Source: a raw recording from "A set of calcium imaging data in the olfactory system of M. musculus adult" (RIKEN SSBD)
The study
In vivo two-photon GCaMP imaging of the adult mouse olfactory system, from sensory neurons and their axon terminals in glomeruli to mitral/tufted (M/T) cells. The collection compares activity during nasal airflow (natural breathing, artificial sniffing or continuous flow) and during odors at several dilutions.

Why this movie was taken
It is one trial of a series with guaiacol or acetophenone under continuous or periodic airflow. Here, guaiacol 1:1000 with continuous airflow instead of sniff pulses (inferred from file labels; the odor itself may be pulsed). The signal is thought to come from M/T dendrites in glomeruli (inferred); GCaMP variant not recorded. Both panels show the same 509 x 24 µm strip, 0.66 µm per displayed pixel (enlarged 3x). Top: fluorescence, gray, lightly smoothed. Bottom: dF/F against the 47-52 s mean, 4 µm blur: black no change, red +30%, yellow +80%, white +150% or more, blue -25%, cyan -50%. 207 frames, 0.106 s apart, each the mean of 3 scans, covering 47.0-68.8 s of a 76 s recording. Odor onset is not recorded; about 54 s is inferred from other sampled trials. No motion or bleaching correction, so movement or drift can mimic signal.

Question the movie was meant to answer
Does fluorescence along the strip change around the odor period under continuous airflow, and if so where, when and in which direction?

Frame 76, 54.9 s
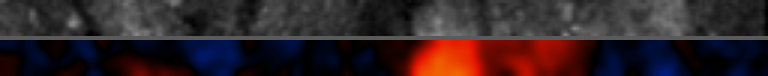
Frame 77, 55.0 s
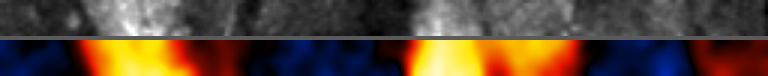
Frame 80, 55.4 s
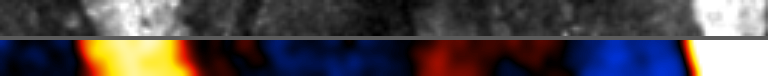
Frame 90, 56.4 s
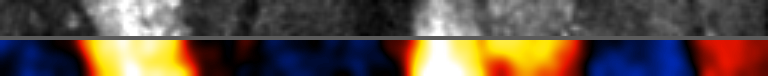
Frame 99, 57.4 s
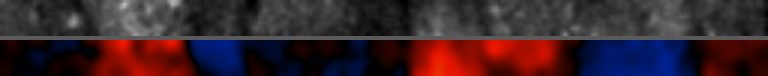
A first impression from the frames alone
One probable glomerulus turns from strong excitation into long suppression. The frames show the patch firing strongly from 55.0 s, weakening with successive bursts, going below rest between bursts from about 59.2 s, and staying roughly 30% below rest from 62 s. It has only begun to recover at 68.8 s. The first responder, with the same burst timing, keeps its full peaks and ends near rest. The sign change is therefore local and outlasts the last burst by at least 8 s. Post-odor suppression of mitral/tufted (M/T) cells is known in general. Less expected is a sign change this large in one excited glomerulus beside an unadapted one. It implies substantial resting calcium, probably from tonic or airflow-driven firing, which is then lost. Candidate causes are lateral inhibition, afterhyperpolarization, or adaptation of one receptor type.

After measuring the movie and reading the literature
An adapting smell unit goes silent for seconds
In 4 of 4 guaiacol trials of one strip, a patch of the mouse olfactory bulb (probably one glomerulus) responds strongly to the odor, weakens puff by puff and then stays below its resting signal for many seconds, while the first-responding patch keeps its full responses; the cause was not tested.

What is untested comes first: nothing here measures the sensory axons or blocks inhibition, so the cause is inferred, and the evidence is one glomerulus-sized patch in one strip.

What is seen is solid. In 4 of 4 guaiacol trials the patch responds strongly to the odor, weakens, and then stays below rest while the first responder averages near rest. In the main movie its bursts fall from +2.7 to +0.3 dF/F while the first responder stays near +5, and its troughs pass below rest from 59.2 s. It is still low at 68.8 s, and in the longest trial at 77-78.5 s, after an unexplained strip-wide event. The drop is about 30% with detector offset included and about 70% with the display's black level removed. A bright neighbour is steady, the image barely shifts, and the suppressed area has the excited area's edges. Averaging, blur or the choice of reference window would not create a drop confined to one patch and visible in the unnormalized panel.

The two periodic-airflow trials add the most. The patch's airflow-locked pulsing falls by 90% in both (about two thirds relative to its own dimmer signal) and regrows at the same phase, while the first responder's pulsing is kept. The picture is not exclusive: patches G, B and F lose part of their pulsing, and the first responder dips briefly after odor. An indicator near its floor could also hide weak input.

Under acetophenone, 2 of 2 trials, the same patch responds once, goes silent during the odor and has not recovered at 68.8 s; the first responder is then suppressed too. So 'beside an unadapted one' holds for guaiacol only. Suppression does not follow how strongly the patches were excited, which argues against an intrinsic afterhyperpolarization, although the odors and dilutions differ.

Loss of this receptor type's drive fits best (about 55%), in line with published glutamate imaging (PMC8059884). Lasting local inhibition (about 27%) remains open: suppression can need postsynaptic circuits (PMC8578712), and output can adapt while input stays relatively stable (PMC8474650). Uneven recovery inside the patch, in 4 of 4 guaiacol trials, is not readily explained by a shared sensory cause alone.

Excitation turning to suppression in M/T glomeruli is already in print (PMC8474650). What I did not find is the loss and regrowth of airflow locking with it. The likely source, Iwata et al. 2017, could not be opened and may show it. Imaging sensory terminals of the same glomerulus under periodic airflow would decide.

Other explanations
1. Lasting intraglomerular or feedforward inhibition, about 27%. For: M/T suppression survives GABA-B block and is eliminated by glutamate blockers (PMC8578712); uneven recovery in A. Against: it would have to hold A near silence for 4-5 s after odor within A's outline. Not tested.
2. Lateral inhibition from other glomeruli, about 10%. For: F is depressed during odor, and A and D are low while G is driven by acetophenone. Against: A's suppression outlasts the bursts of D and G by about 8 s. Unseen glomeruli are not excluded.
3. Afterhyperpolarization of M/T cells, about 6%. Against: suppression does not scale with signal. D integrates 16.5 under guaiacol without lasting suppression, but 0.70/0.72 under acetophenone with -0.48/-0.54; A integrates 6.4/6.7 (guaiacol, continuous) vs 1.7/2.75 (acetophenone), yet recovers later with acetophenone. For: D's brief dips after guaiacol could be of this kind. Clipping and indicator saturation weaken the comparison, and D under acetophenone may be inhibited by another route.
4. Motion, focus, bleaching or display, under 2%.

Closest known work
Nearest opened: PMC8474650 (passages). Two-photon M/T glomerular output; 18/500 measurements change polarity to suppression on repeated odor, and output adapts more than input. Same: excitation turning to suppression beside ordinary glomeruli. Differs: separate presentations 6 s apart, typically a slow first rise. Left as new, within what I read: loss and regrowth of airflow locking, and uneven recovery within one patch.
PMC8059884 (passages): glutamate and calcium together; adapting and suppressive responses track glutamate. Differs: suppression scored to 500 ms after odor end.
PMC4585128 (passages): 30 s odor reduces later responses for minutes, attributed to peripheral adaptation. Differs: test responses, not resting signal.
PMC8578712 (passages): supports the inhibition rival.
PMC3610170, PMC4672005 (passages): habituation or adaptation across sniffs. PMC6397952 (passages): responses to concentration decrements. PMC7378796 (passages): airflow locking of M/T calcium.
Not open: PMC3761593 (odor afterimage) and PMC6666444 (peripheral adaptation); either could narrow the novelty.

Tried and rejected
Motion, focus, bleaching: rejected. The right-edge registration failed (14.85 px in movies 30 and 25; window contains active tissue) and was not used; where it worked, shifts were up to 1.75 px. Zero-valued clipping in A: none during suppression, but the display floor prevents a true depth. Whole-strip change after guaiacol: rejected, since ref, C, E and F average within 0.1 of rest. D as a generally unadapted patch: rejected, only for guaiacol. My earlier wording that only the adapted glomerulus loses airflow locking: withdrawn, because G, B and F lose part of it. The 65.0 s value for slow pixels in a check is a search default and not used.
Could processing produce it? Averaging 3 scans and 4 µm blur can soften but not create a patch-confined drop that is also in the gray panel. Black-level subtraction inflates its percentage. The 47-52 s reference could exaggerate a drop if rest were elevated then; in movie 29, referenced to 39-44 s, A is still -0.06 at 53-54.3 s, then about -0.7. The excerpt ends before recovery.

